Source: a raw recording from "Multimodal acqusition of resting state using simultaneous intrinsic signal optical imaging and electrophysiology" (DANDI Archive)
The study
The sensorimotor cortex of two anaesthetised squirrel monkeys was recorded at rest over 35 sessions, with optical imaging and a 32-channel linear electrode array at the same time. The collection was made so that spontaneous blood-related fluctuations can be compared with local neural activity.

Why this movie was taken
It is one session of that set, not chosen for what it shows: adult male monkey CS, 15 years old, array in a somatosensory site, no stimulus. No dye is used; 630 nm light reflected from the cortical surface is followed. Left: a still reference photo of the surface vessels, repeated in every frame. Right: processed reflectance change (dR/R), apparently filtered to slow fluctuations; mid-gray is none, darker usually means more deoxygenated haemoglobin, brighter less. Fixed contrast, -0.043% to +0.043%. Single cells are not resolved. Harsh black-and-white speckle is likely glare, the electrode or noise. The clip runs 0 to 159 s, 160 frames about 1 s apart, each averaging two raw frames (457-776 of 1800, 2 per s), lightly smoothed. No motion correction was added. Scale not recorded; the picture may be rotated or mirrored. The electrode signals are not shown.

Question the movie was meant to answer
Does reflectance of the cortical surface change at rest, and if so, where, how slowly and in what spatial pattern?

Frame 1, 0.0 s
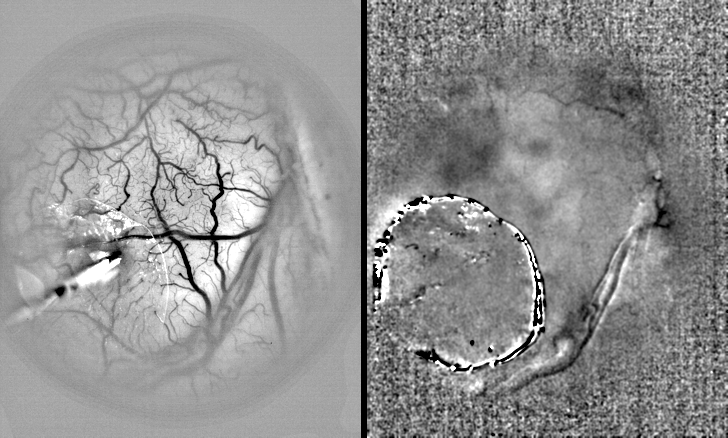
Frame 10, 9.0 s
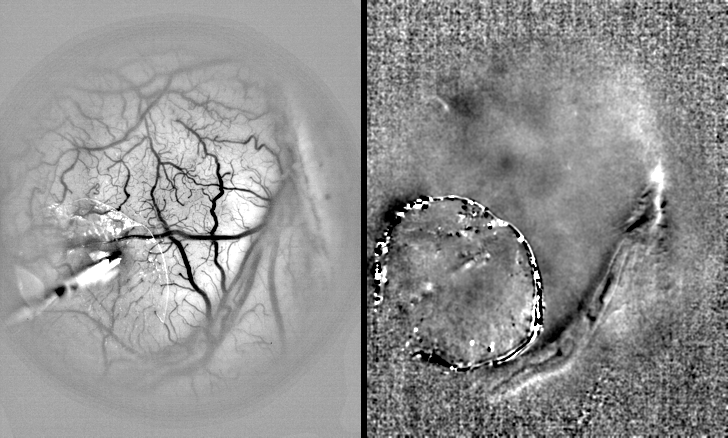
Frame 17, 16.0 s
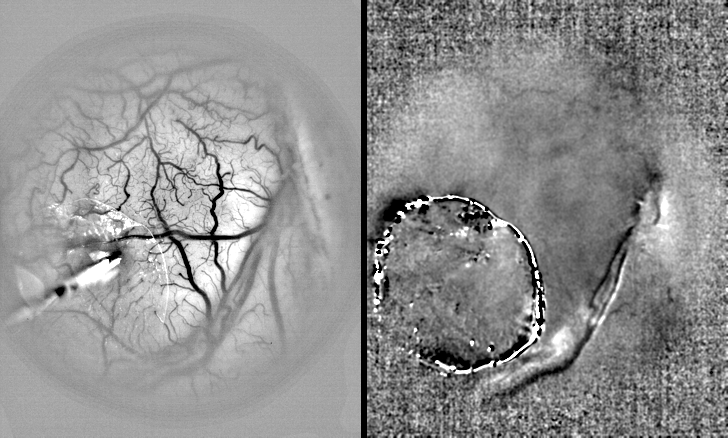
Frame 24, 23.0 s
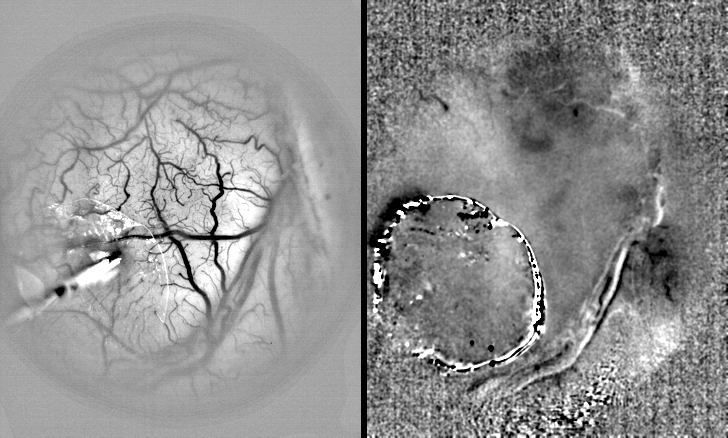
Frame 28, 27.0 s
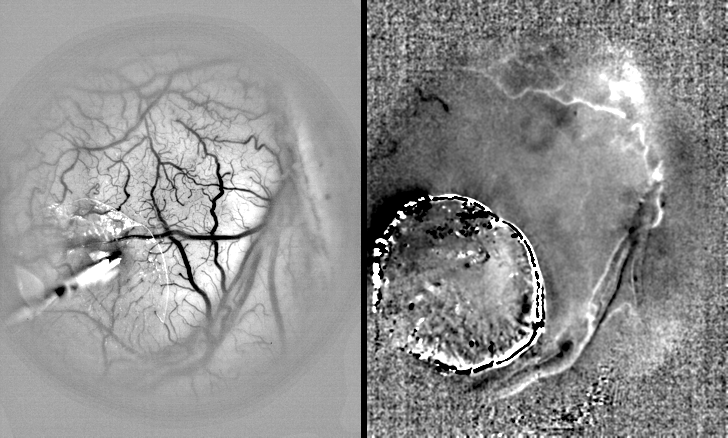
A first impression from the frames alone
Two adjacent fixed foci that repeatedly switch sign, often against each other. Seen: two compact sites a few spot-widths apart return at nearly the same places. Both are dark at 35-36 s, and both remain as small dark cores at 39-40 s. At 48-54 s the site on the opposite-side flank is bright while its neighbour is dark. At 66-69 s only the first is dark. At 122-125 s the first is dark beside a bright neighbour, and at 131 s the pair is reversed, bright then dark. The notes mention recurring dark spots but not a fixed pair with changing relative sign. Established: 630 nm contrast weights deoxyhaemoglobin and blood volume. Inference: these may be two neighbouring penetrating-vessel units, or two small functional domains, that are coupled but compete for flow or alternate in activity. A shared systemic drive alone would not make neighbours take opposite signs. Positions were matched by eye on the contact sheets.

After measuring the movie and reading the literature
Two neighbouring cortical spots sometimes fluctuate oppositely
In one resting recording of an anaesthetised squirrel monkey, two small neighbouring spots of cortex brightened and darkened out of step, and often oppositely once the shared signal was removed, but in a second recording of the same cortex they mostly moved together.

What fails comes first. Without removing the shared background, the two sites are about as often alike as opposed: 7 of 21 turning points are clearly opposite and 6 clearly the same, and r = -0.15 cannot be told from zero (P = 0.50). Subtracting a surrounding ring gives r = -0.02. The "both dark" event at 35-36 s involved a third site about 10 px from the usual one. In the one other session of this cortex that could be tested, the pair moves together in 18 of 21 turning points.

What stands: two compact foci lie 24 px apart among fine branches, and their positions agree within 2-4 px between halves of the clip. The reversals at 48-54, 66-69, 122-125 and 131 s are in the un-high-passed values. Random pairs at this spacing normally rise and fall together (median r 0.68), so near-zero correlation between neighbours is itself unusual (P = 0.0035, uncorrected for choosing the pair). After subtracting the local background, 14 of 18 turning points are clearly opposite, r = -0.65, with P about 0.03-0.04 against scan-corrected and equal-spacing nulls. That subtraction favours negative values, and the authors' slow filter leaves few independent cycles, so processing may contribute. Two further sites join in a checkerboard holding 53% of local variance; it is not just a pair.

The second session, rec_16217854, was aligned by its vessels (vessel correlation 0.74). Site A is again a focus; site B is not clearly one. Correlation is 0.81 raw and 0.56 after subtraction, and the checkerboard is no stronger there than elsewhere. Opposed pairs of foci occur in all six movies, 18 of 278 in the other five and 4 of 12 here, so this clip has more than its share, which speaks against pure chance, though its pairs share sites.

The best account, an inference at about 65%, is patchy slow blood fluctuation in which neighbouring patches drift in and out of phase. Lasting competition for flow is unlikely because the relation reverses. Motion predicts negligible amplitude, although its fitted term correlates up to 0.57 with the foci. Whether the patches are vascular territories or functional domains is untested: that needs electrode signals, an angiogram, a body map and unfiltered frames.

The record does not mention this, and no source paper was found. The nearest paper opened, PMC6099526, describes small cortical regions with their own slow oscillations in humans. What remains new is one example in one monkey, opposed in one session and joint in another.

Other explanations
1. Small functional domains with separate activity as the source, about 35% (may coexist with the best explanation). For: compact, not vessel-shaped, somatosensory site; A recurs. Against: no body map; B does not clearly recur; relation reverses in 854.
2. Separate penetrating-vessel territories with independent vasomotion as the source, about 35%. For: slow band; surface vessels change sign too. Against: foci lie among fine branches, not on a visible trunk; no angiogram.
3. Competition for flow between neighbours, about 5%. For: opposition here. Against: lasting competition should persist, but 18 of 21 turning points agree in 854.
4. One patch moving from A to B, about 7%. For: most negative raw correlation at about +5 s lag; phase wanders (mean -114 degrees, concentration 0.35); spots shift about 7-10 px at 34-40 and 122-125 s. Against: standing spots in the kymograph and a standing leading mode.
5. Motion, under 5%. A shift model explains 0.5% of cortical variance outside the foci and predicts negligible amplitude at them. Against that dismissal: its fitted horizontal term correlates 0.57, -0.50, 0.53 and -0.43 with A-D, and the reference is contrast-stretched.
6. Processing, about 20% as a contributor to the opposition. My spatial high-pass favours negative correlation at this spacing (random pairs reach -0.62 at the 5th percentile). The authors' temporal filter leaves few independent cycles, so chance opposition is easier; their other processing is unknown.

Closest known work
Nearest: PMC6099526 (opened, passages). Human cortex during surgery: slow haemoglobin oscillations confined to small, sometimes overlapping regions with different frequencies and with phase varying by up to 15 s within a region. Same: local patches of slow change out of step. Differs: human, about 0.1 Hz narrow band, stationary during recording. Left as new: only the described example in squirrel monkey somatosensory cortex, opposed in one session and joint in another.
PMC5167001 (opened, passages): fMRI in anaesthetised monkeys; millimetre-scale resting connectivity between digit regions. Differs: coarser; the passages read do not report opposed neighbours.
PMC4644798 (opened, passages): review; evoked focal spots of about 1 mm in somatosensory cortex; says columnar resting connectivity had not been achieved. Differs: evoked.
PMC10423917 (opened, passages): mouse; spontaneous oscillation may be vascular as well as neural. Differs: no opposed foci in the passages read.
PMC3961585 and PMC3723346: attempted, not in the open collection.

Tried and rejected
Rejected: that all listed events involve the same two sites. Rejected: opposition as a fixed property; under +/-5 px jitter of both sites r in 854 is -0.33 to 0.76, median 0.56, against -0.77 to -0.29 here; one 40 s quarter of 854 is near zero, -0.03. Rejected, with caveats: motion as main cause. Weak: whole-map repeat of high-variance places between 850 and 854, Spearman 0.17 (shift null 95th percentile 0.15, maximum 0.195). Subtracting a fixed surrounding ring instead of a local blur gives r = -0.02, not negative. Registration: vessel correlation 0.74 after fitting, 854 found again by an independent search (0.47 against about 0.35). Not possible: all 1800 frames, unfiltered data, electrode signals, angiogram, body map.

